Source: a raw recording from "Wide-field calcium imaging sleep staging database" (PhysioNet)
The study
A collection of GCaMP recordings from 12 mice, acquired at 16.81 Hz and scored by the authors in 10 s epochs as wake, NREM sleep, REM sleep or artefact. It pairs cortical calcium activity with sleep stage.

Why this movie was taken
It is one recording of many, and nobody chose it for what it shows, so it may be uneventful. This minute was picked to hold a change of scored state if there was one: 0-30 s is scored NREM and 30-60 s REM. No stimulus is mentioned. One panel shows live widefield GCaMP fluorescence over the whole dorsal cortex, front apparently up; single cells are not resolved. Mid-grey is baseline, white +2.2%, black -2.2%; outside the brain is black. Contrast is fixed within the movie but differs between movies. The 504 frames span 60 s, each the mean of 2 and enlarged 4-fold. Spatial scale, genotype and exact GCaMP version are not given. The whole-brain mean appears to have been removed, so shared slow waves are hidden and regions can look opposed.

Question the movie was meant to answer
How is calcium signal distributed over the dorsal cortex in each scored state, and does its spatial pattern or timing differ between them?

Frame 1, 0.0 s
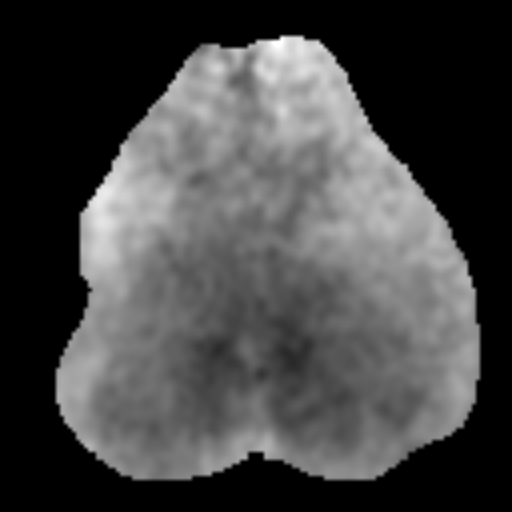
The dorsal cortex of a mouse is asleep here, scored NREM. Its two hemispheres meet at the midline, with frontal and motor areas toward the nose, somatosensory areas along the flanks, and retrosplenial and visual areas at the back. GCaMP brightens when spiking and synaptic input raise calcium, so each patch reports the pooled activity of many neurons and their processes. In NREM, thalamocortical and corticocortical circuits are known to alternate between active up states and silent down states, often as waves travelling across cortex. In REM, cholinergic drive usually suppresses these slow waves, while the areas engaged can change. The recording asks whether spatial pattern or timing differs as this animal passes from one state to the other.

At this moment frontal and lateral cortex sit above the posterior medial cortex, which is lowest in a pair of patches flanking the midline, probably retrosplenial. That near-mirror arrangement fits hemispheres coupled through the callosum and shared subcortical input, though the frontal pole and lateral margin are not equally bright on the two sides. Because the whole-brain mean appears to have been removed, the posterior may simply be less active than the rest rather than silent, and one frame cannot show a slow wave or identify NREM.

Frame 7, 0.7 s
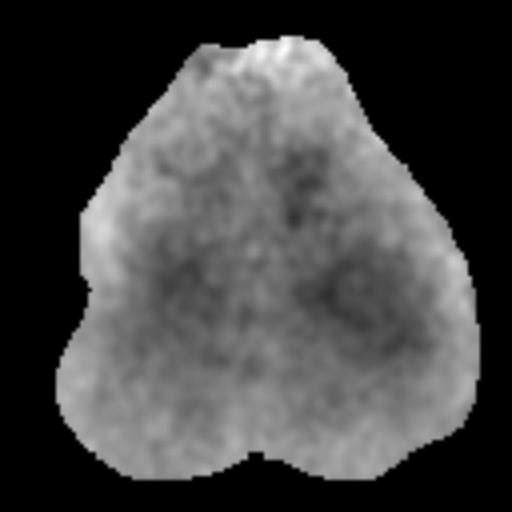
The sleeping cortex shifts its relative calcium minimum from posterior medial areas to parietal and somatosensory cortex within about 0.7 s. The probable retrosplenial low fades in the first 0.1-0.2 s and leaves a fairly even map. From about 0.4-0.5 s a new low develops on both flanks, first compact in one hemisphere, then broader and deeper in the other, where a separate patch of medial motor cortex also drops. Posterior cortex, likely including visual areas, meanwhile rises to or above baseline.

This pace suits NREM slow activity, in which groups of neurons enter down states at different times and GCaMP decay smooths the transitions. The rough bilateral match suggests callosal or thalamic coordination, while the unequal depth suggests some local timing. The first low fades before the new ones form, so a wave travelling between them is not demonstrated. With the mean removed, the flanks may have quietened or simply missed a rise elsewhere. The frontal pole and one lateral margin stay high, perhaps reflecting slower signals or edge effects.

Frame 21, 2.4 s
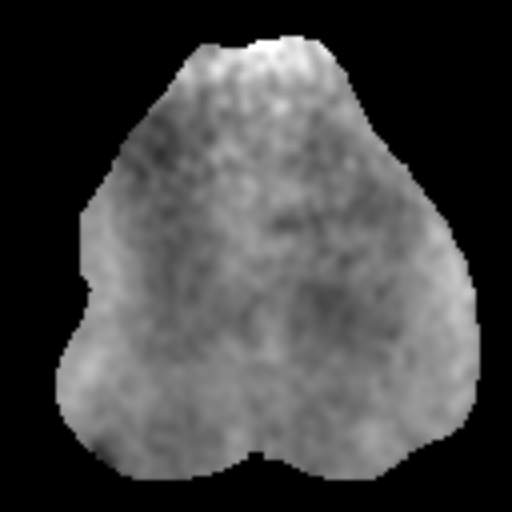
The somatosensory and parietal areas go through a second, stronger relative calcium low. The first flank lows persist to about 1.0 s and weaken by 1.3 s. Both sides then deepen together by 1.6 s, stay low at 1.8 s and largely recover by 2.4 s. A recurrence after roughly 0.6-0.8 s fits NREM slow or delta-range activity, probably with local circuits re-entering a down state together through callosal or thalamic links, though two cycles do not establish a rhythm. The deeper low has switched hemispheres, so the earlier imbalance was not a fixed difference between the two sides.

As the flanks recover, a new low appears in the anterolateral frontal cortex, probably motor, of the hemisphere that had just been deepest, with only a weak counterpart opposite. At 2.1 s, nearer-baseline cortex separates it from the fading flank low, so a separate local event is as plausible as a forward-travelling wave. With the mean removed, strong activity elsewhere could exaggerate any of these lows.

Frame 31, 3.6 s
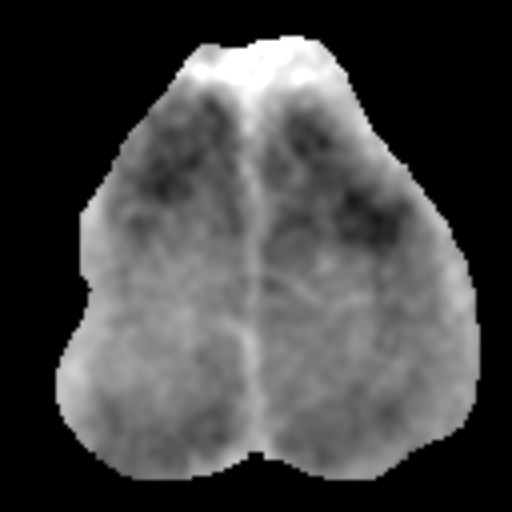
The anterolateral frontal cortex, probably motor, enters a sustained low in both hemispheres. It deepens first on the side that led at 2.4 s, the opposite side catches up by about 3.0-3.2 s, and by 3.6 s both lows reach toward medial frontal cortex. This fits local NREM down states recruiting their counterparts through callosal or thalamic links. Posterior, probably visual, cortex dips from about 2.6 s and partly recovers by 3.6 s, while the somatosensory and parietal flanks return near baseline. Separate front and back lows argue against one simple travelling wave.

From 3.2 s the midline and then fine branching lines, probably the sagittal sinus and its veins, stand out above the tissue as the frontal pole rises sharply. Vessels do not fire, so a cortex-wide calcium fall, subtracted as the mean, could have left these weakly labelled areas falsely high; blood-volume change or slight movement could also contribute. The frontal pole's rise is therefore poor evidence of activation.

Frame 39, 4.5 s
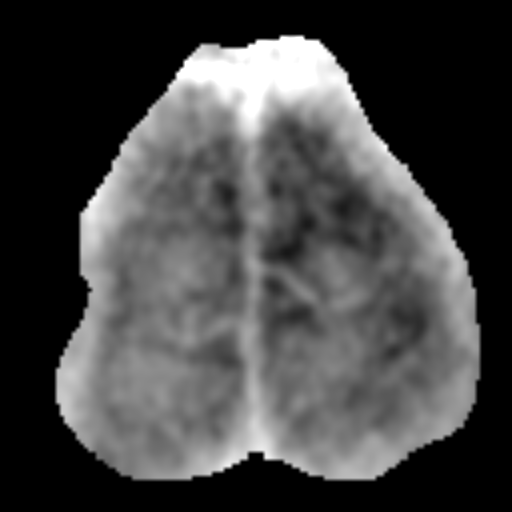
The frontal low moves toward the midline and becomes lopsided. In one hemisphere the anterolateral, probably motor, patch fades from about 3.9 s while a medial motor strip deepens by 4.4-4.5 s. In the other, the anterolateral low persists and joins a patch beside the midline, skirting a nearer-baseline area that is probably limb somatosensory cortex. That uneven boundary suggests motor and sensory circuits are partly independent here. The medial tissue was already somewhat low, so staggered local changes explain the shift as well as a travelling wave does.

By 4.5 s, lateral somatosensory cortex in the more affected hemisphere and small medial parietal or retrosplenial patches on both sides also drop, while visual cortex recovers further. The frontal low has now lasted about 2 s, long for the single down state implied earlier; repeated down states or a slower fall in activity are likelier. The veins and frontal pole remain high, so a hidden global fall or blood-volume change may still contribute.

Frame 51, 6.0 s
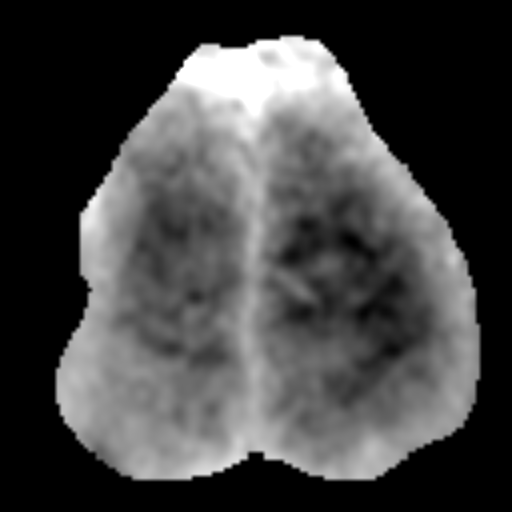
The low spreads from motor into somatosensory cortex, mainly in the more affected hemisphere. There, lateral somatosensory cortex deepens from about 4.8 to 5.5 s and joins the frontal low in an arc around the probable limb area, which holds out until about 5.7 s and then partly darkens by 6.0 s. The most anterior motor cortex eases, so the low's centre moves backward. The opposite hemisphere follows weakly: its medial motor patch fades by 5.2 s, then a broader motor and somatosensory low develops by 6.0 s.

This late recruitment makes the motor-sensory separation noted at 4.5 s look temporary. Slow waves often travel front to back, but lateral somatosensory cortex was already low, and a shift lasting over a second is slow for one wave. Successive local down states, or a slower change in excitability, are likelier. Visual cortex stays nearer baseline. Some narrow dark streaks may follow vessels, so changes in blood absorption could contribute.

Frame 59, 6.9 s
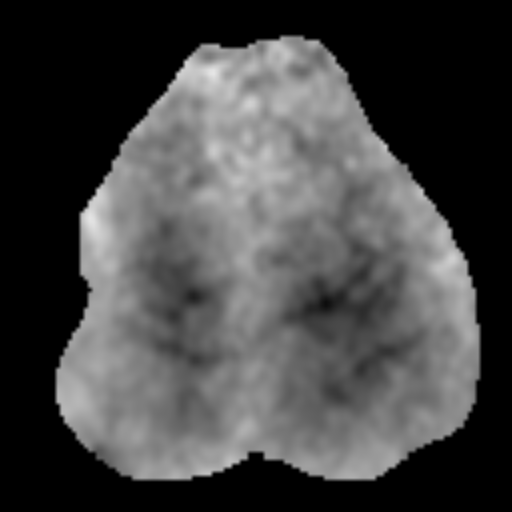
The frontal half of cortex comes out of its long relative low while posterior somatosensory and parietal cortex stays down. The low peaks at 6.1 s around the probable limb area of the more affected hemisphere. Motor cortex then recovers quickly by 6.3-6.4 s, and the limb surround more gradually by 6.6-6.9 s. The remaining lows are now more alike on the two sides, as if frontal circuits had returned to an up state before those behind them. That front-to-back order of recovery resembles NREM slow waves described elsewhere, but no clear moving front shows it is propagation.

The frontal pole and sagittal sinus lose their excess as the tissue recovers, which supports the idea that a hidden global calcium fall had made them look high. It cannot be the whole story, because the pole fades by 6.4 s on one side and only by 6.9 s on the other; local activity or blood volume probably adds to it. The branching dark lines within the remaining lows look vascular, so blood absorption may exaggerate their depth.

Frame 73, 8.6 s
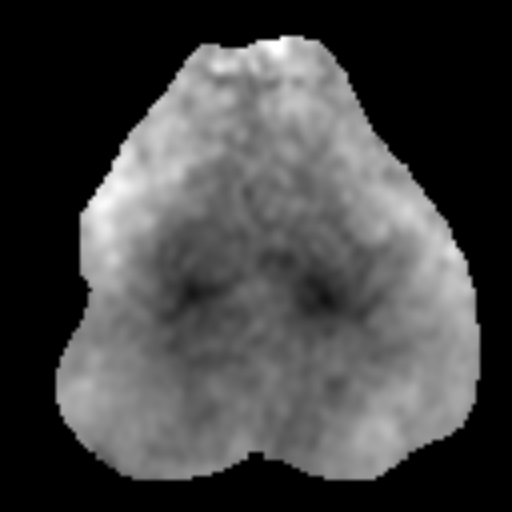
The parietal and somatosensory areas ease gradually until 8.2 s, then drop together again on both sides within about 0.2 s. The fresh low is nearly symmetric, unlike the lopsided frontal one, which fits both hemispheres entering a down state through shared callosal or thalamic drive. By 8.6 s its lateral parts lighten while it extends into medial motor cortex and across the midline, so the low becomes more medial rather than simply expanding.

Anterolateral cortex, probably orofacial sensory and motor areas, has a different time course. In the stronger hemisphere it gains about 1% between 6.5 and 8.2 s, while the parietal areas are still recovering, and only about 0.3% more as they fall. Most of its rise therefore cannot be a mirror image of the medial fall produced by mean removal; a local gain in activity, or a slow recovery from its earlier low, is likelier. The frontal pole also brightens, this time without the sagittal sinus, so a hidden global fall explains the pole less well here. The deepest points stay near their earlier sites, suggesting that fixed vessels or local tissue properties shape these lows.

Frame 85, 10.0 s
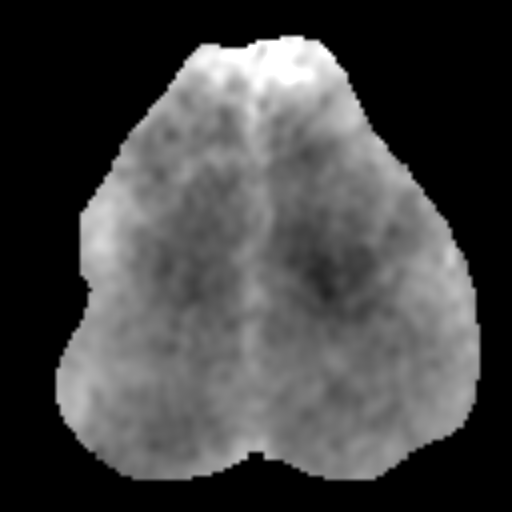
The parietal and somatosensory areas leave their paired low and then fall together once more. The two centres stay deep until about 9.3 s and recover to roughly half their depth by 9.8 s, sooner in one hemisphere. At 9.9 s both drop again by 0.5-0.6% within 0.12 s. The fall is paired, which fits shared callosal or thalamic drive, but by 10.0 s one side is already lifting while the other keeps a deep parietal core, so recovery is local. Motor cortex darkens patchily over 9.5-10.0 s, mostly in the medial strip of the hemisphere that stays low, as the anterolateral excess drains away. No front crosses from parietal to motor cortex, so staggered recruitment fits at least as well as a back-to-front wave.

The frontal pole climbs on one side from 9.5 s and jumps close to the top of the scale on both sides at 9.9 s, in the same instant as the parietal drop and the appearance of the sagittal sinus. That coincidence repeats the pairing seen near 3.6 s. A sudden widespread calcium fall hidden by mean removal could explain all three, with movement as an alternative; blood volume alone is too slow for a change in 0.12 s.

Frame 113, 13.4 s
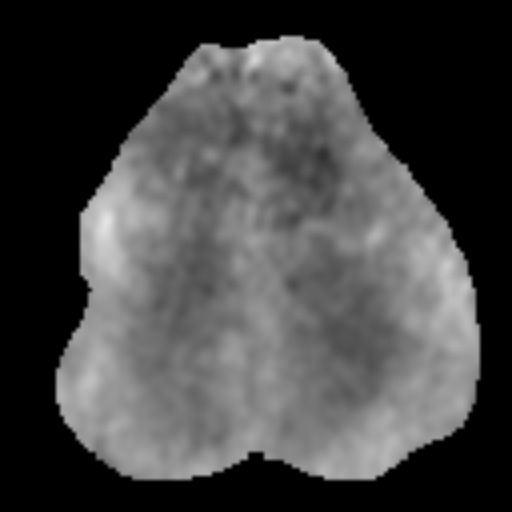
The sleeping cortex moves its relative low through three paired regions in about 2 s. As the parietal core fades by 10.6 s, posterior, probably visual, cortex begins to fall and is deepest on both sides at 11.1-11.3 s. Motor cortex drops bilaterally by 11.5 s, overlapping a visual low that lingers in one hemisphere, and parietal and somatosensory cortex falls again at 12.1-12.3 s, now deeper in that hemisphere. The lows appear in back and front without crossing the tissue between them, even when followed in steps of 0.1-0.2 s, so separate paired down states, coordinated by callosal or thalamic input, fit better than one travelling wave. Visual cortex clearly takes part, having stayed nearer baseline in most earlier episodes.

Parietal cortex then eases at 12.5 s as anterolateral motor cortex dips on both sides, and falls once more at 13.0-13.1 s together with medial motor cortex of the opposite hemisphere. The parietal areas thus go down about once a second here, with motor cortex filling the gap, a delta-like alternation between the two. By 13.4 s the parietal lows are shallower and one motor low persists. The sagittal sinus fades by 12.3 s and the frontal pole more slowly, consistent with a hidden global fall ending, plus a slower local or blood-volume signal at the pole.

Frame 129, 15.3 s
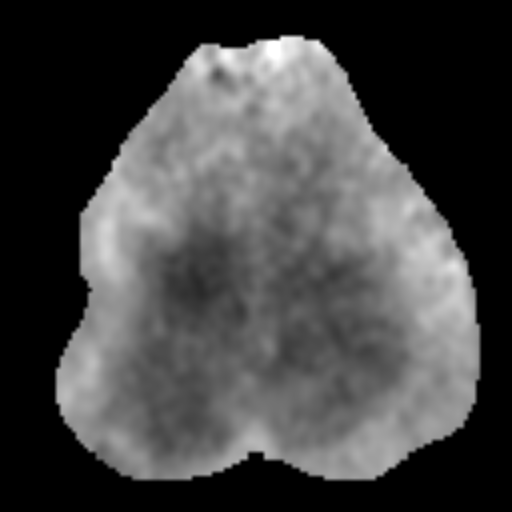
The sleeping cortex shifts its relative low from motor to posterior areas, this time more gradually. The motor low left at 13.4 s was not just fading: it deepens on both sides at 13.7 s, then largely lifts by 14.0 s, a brief paired dip that fits a local down state. A weaker remnant lasts in one hemisphere until about 14.9 s. Parietal and somatosensory cortex dips modestly at 14.0 s and eases at 14.3 s. From 14.7 s it falls again, joined at 14.9 s by probable visual cortex, mostly in the hemisphere opposite the motor remnant. By 15.3 s one parietal core is deepest, but the low covers much of posterior cortex on both sides.

Parietal and visual circuits are probably losing activity together, unlike their separate lows around 11-12 s. Rising frontal and lateral signal may partly reflect mean removal. The frontal pole brightens beside a dark streak, without a clear sagittal sinus, so slight movement or vascular change there is plausible.

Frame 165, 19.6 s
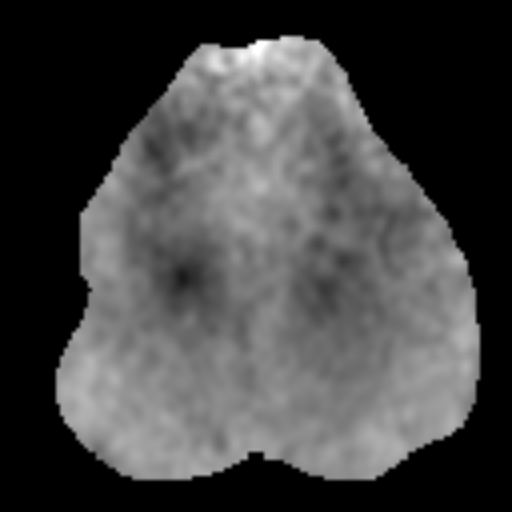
The sleeping cortex, still scored NREM, keeps returning to a parietal and somatosensory low while the regions that join it change. The posterior low lifts almost completely by 16.0 s. Medial motor cortex then drops on both sides and parietal cortex follows, deepest in one hemisphere at 17.0 s, with a brightened sinus and frontal pole. The same parietal core falls again at 17.5 s, now with probable visual cortex and no longer with motor cortex, lifts to half its depth by 17.7 s, and falls with its partner at 18.2 s, when the visual low has moved to the opposite hemisphere. A longer parietal low follows, deepest at 19.2 s, and narrows by 19.6 s. The returns at 17.0, 17.5, 18.2 and 19.2 s show a series of separate down states at roughly 0.5-1 s intervals rather than one sustained low, each recruiting a different partner.

An anterolateral frontal low, probably motor, deepens from about 18.4 s in the same hemisphere, with a more diffuse counterpart opposite. Medial and anterolateral frontal areas thus fall at different times, suggesting distinct circuits enter down states separately. The repeated parietal site could reflect strong local or thalamic coupling, though a fixed vessel may sharpen its compact core.

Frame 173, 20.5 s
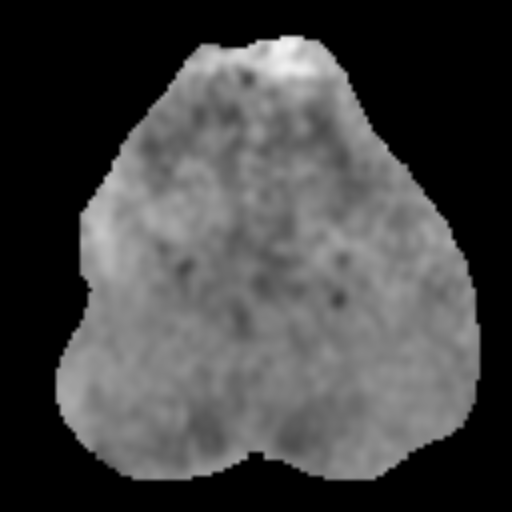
The parietal and somatosensory areas come out of their paired relative low, and the deficit passes to medial cortex. One side's low is faint by 19.9 s; the deeper core opposite shrinks through 20.2 s and is nearly gone by 20.4 s. What remains there is a few pinpoint dark spots on both sides, too small for a cortical area, which strengthens the suspicion that vessels sharpened those cores.

As they recover, the anterolateral frontal low spreads toward the midline by 20.4 s, medial motor and medial parietal or retrosplenial tissue dips, and a pair of posterior patches, probably medial visual or retrosplenial cortex, emerges between 20.2 and 20.5 s. These new lows are shallow and far apart, with near-baseline cortex between much of the front and back, so circuits probably enter down states separately rather than in one wave. The posterior pair's symmetry fits callosal or thalamic coordination. Because the mean is removed, flank recovery could itself make medial areas look lower.

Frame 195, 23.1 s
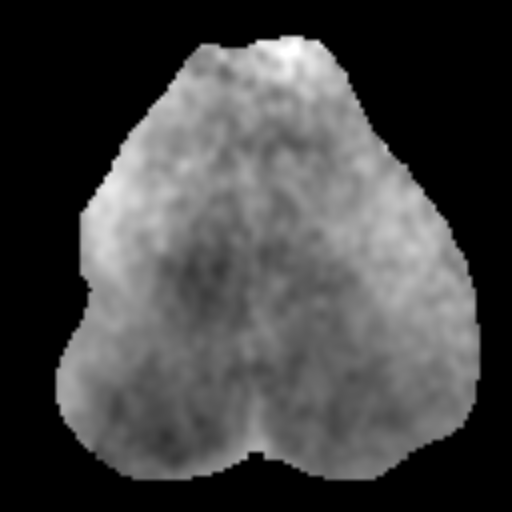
The sleeping cortex moves its relative low from medial motor areas into parietal and visual cortex, in alternating steps. Motor and parietal areas dip together at 21.0 s. Parietal cortex eases by 21.4 s while probable visual cortex falls in one hemisphere and stays low at 21.8 s. At 22.3 s the low returns to parietal cortex on that side as visual cortex lightens, then visual cortex drops on both sides at 22.7 s. By 23.1 s both regions are low and motor cortex has largely recovered. This back-and-forth fits NREM parietal and visual circuits entering down states separately before overlapping, rather than one front-to-back wave, though samples 0.4 s apart could miss fast spread.

The deep parietal low at 22.3 s is broad and lacks the pinpoint spots seen until 21.8 s, so vessels cannot be its whole explanation. Lateral, probably orofacial and barrel, cortex stands high on both sides, by local activity or mean removal. The posterior midline, probably sinus, brightens too, so a hidden global fall may contribute.

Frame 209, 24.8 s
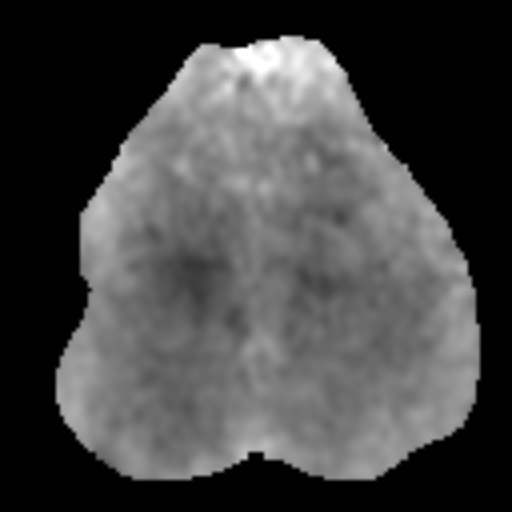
The posterior cortex falls, recovers and falls again, with parietal and visual areas now moving mostly together. Their shared low eases by 23.4 s, deepens on both sides at 23.7 s, then lifts by 24.2 s, visual cortex sooner and more fully than parietal. By 24.6 s it returns, and at 24.8 s parietal and somatosensory cortex holds the deepest core, in the same hemisphere as before, while visual cortex lightens again. Falls just under a second apart fit NREM delta-range up and down states, with both regions probably sharing thalamic or corticocortical drive here, after alternating around 22 s.

Anterolateral motor cortex opposite the deep core dips mainly during the posterior recovery at 24.2 s, so the front is again partly independent. Lateral orofacial and barrel cortex loses much of its excess by 24.2 s and does not fully regain it when the parietal low returns. That makes mean removal alone a weaker explanation for its earlier brightness; local activity probably contributed. Small dark spots reappear near the parietal lows, probably vessels.

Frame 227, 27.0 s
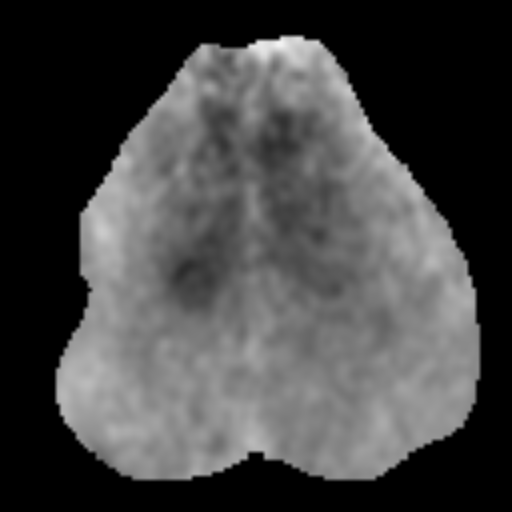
The sleeping cortex, still scored NREM, moves from a broad posterior low to one running along medial frontal, motor and parietal cortex. Parietal and visual areas bottom out together on both sides at 25.2 s, then mostly recover by 25.9 s, a brief paired fall that fits a shared down state. Anterolateral motor cortex dips weakly from 25.5 s. Medial frontal cortex, probably secondary motor, then deepens through 26.6-27.0 s, strongest opposite the parietal core. That core returns as a compact spot at 26.6 s and broadens by 27.0 s, so neural activity probably adds to any vascular spot. Parietal circuits thus fall with visual cortex first and with medial motor cortex next, as if switching partners. The patchy frontal onset shows no clear travelling front.

The midline, probably sinus, stands out at 25.2 s with a bright frontal pole, again suggesting a hidden global fall. By 27.0 s the pole has dimmed, first on one side, while a thin midline remains visible, so the two do not share a single cause.

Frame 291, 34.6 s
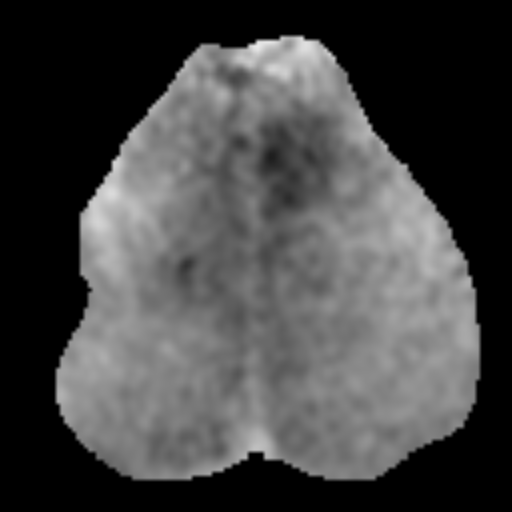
The cortex crosses the scored NREM-to-REM boundary at 30 s without an abrupt switch in its map. The medial motor low is deepest on both sides at about 27.4 s (near -1.1%), lightens by 28.1 s, and returns at 28.6 s with paired parietal lows before the map flattens near 30 s, so NREM-like falls run up to the boundary. Motor and parietal areas fall together again at 32.1 s; by 33 s the low is mainly bilateral motor, and by 34.6 s it is strongest in one hemisphere's medial motor cortex, with a weak strip along the midline.

Visual cortex meanwhile stands slightly above baseline (about 0.1-0.3% on average), after lying near -0.35% at 20-25.5 s, while retrosplenial cortex stays near or below baseline. Other mouse imaging finds motor cortex suppressed and visual and retrosplenial cortex raised in REM, with REM-like maps already appearing in the 20 s before it (PMC9653484). The fall in motor and rise in visual cortex fit part of that, though mean removal could lift visual cortex as motor cortex falls.

At 30.9 s parietal and, more weakly, retrosplenial cortex drop on both sides as the sinus and one side of the pole brighten, and the pattern is gone 0.12 s later. GCaMP rarely recovers that fast, so a twitch moving the brain is at least as likely as a slow wave. The pole stays low on one side from about 27.6 s, a slow change rather than a flicker.

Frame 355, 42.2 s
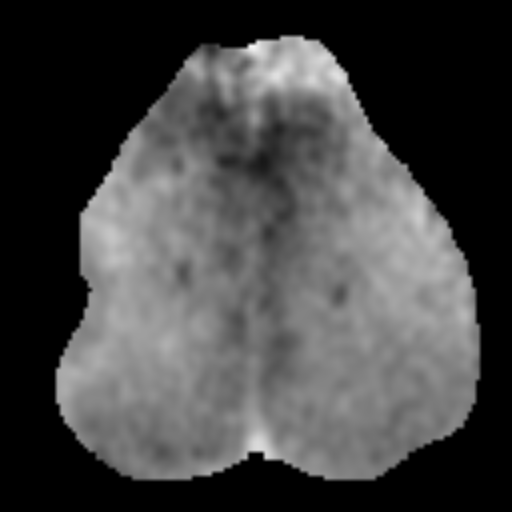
The cortex, now scored REM, keeps its main relative low in motor areas, broken by three very brief posterior falls. One hemisphere's medial motor low at 34.6 s gains a medial motor and parietal partner opposite by 35.9 s, becomes bilateral frontal motor by 37.1 s, and eases from about 38.4 s to a nearly even map at 40.9 s. Motor cortex is low again at 42.2 s, with the low now crossing the midline. Motor suppression is reported in REM elsewhere (PMC9653484), though this animal's motor cortex was also low at times in NREM.

At 37.7, 39.6 and 40.3 s parietal, medial and retrosplenial cortex drop together on both sides while the frontal pole or sinus brightens, and each pattern is largely gone within 0.12-0.24 s. Their maps are nearly identical, and match the one at 30.9 s. They are much shorter than the NREM lows, which lasted from about 0.3 s to seconds, and faster than GCaMP or blood volume usually recovers. A muscle twitch shifting the brain, or a twitch-linked cortex-wide burst hidden by mean removal, is a likelier cause than a remnant slow wave, but no movement was recorded. After 39.6 s visual cortex stays low in one hemisphere for about a second, so some slower local change accompanies them.

The midline low and isolated paired parietal spots at 42.2 s suggest vessels contribute; sleep, REM included, is known to raise cortical blood volume (PMC7758068).

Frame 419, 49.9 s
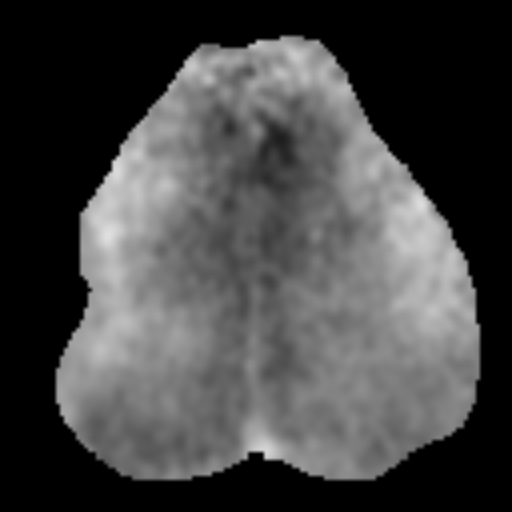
The REM-scored cortex settles into a steadier medial-to-lateral division. Medial motor cortex remains the main relative low, deepest in one hemisphere at 44.4 s and broad on both sides by about 47 s. Lateral, probably barrel and orofacial, cortex stays high on both sides.

At 44.4 s medial motor, parietal and retrosplenial cortex are suddenly low together beside a bright sinus, the retrosplenial part falling by over 1% in 0.12 s and recovering over about half a second. In the same instant lateral cortex rises on both sides, keeps climbing to 45.3 s and falls back by 45.8-46.0 s. A whisker or facial twitch would explain this order, a brief disturbance and then about a second of extra activity in face areas; in infant rats, REM twitches are known to drive strong sensory feedback (PMC4995095). No movement was recorded here, and mean removal could add to the lateral rise at its start, but not once the medial areas have recovered.

Parietal cortex otherwise stays near or slightly above baseline, without the deep paired cores common in NREM, until the medial low spreads into parietal and probable limb somatosensory cortex by 49.5-49.9 s. This fits REM weakening synchronous down states. Visual cortex is mildly low from about 46 s, so the retrosplenial and visual rise reported elsewhere is not seen. The paired parietal spots are gone by 46.0 s, suggesting a changing vascular signal.

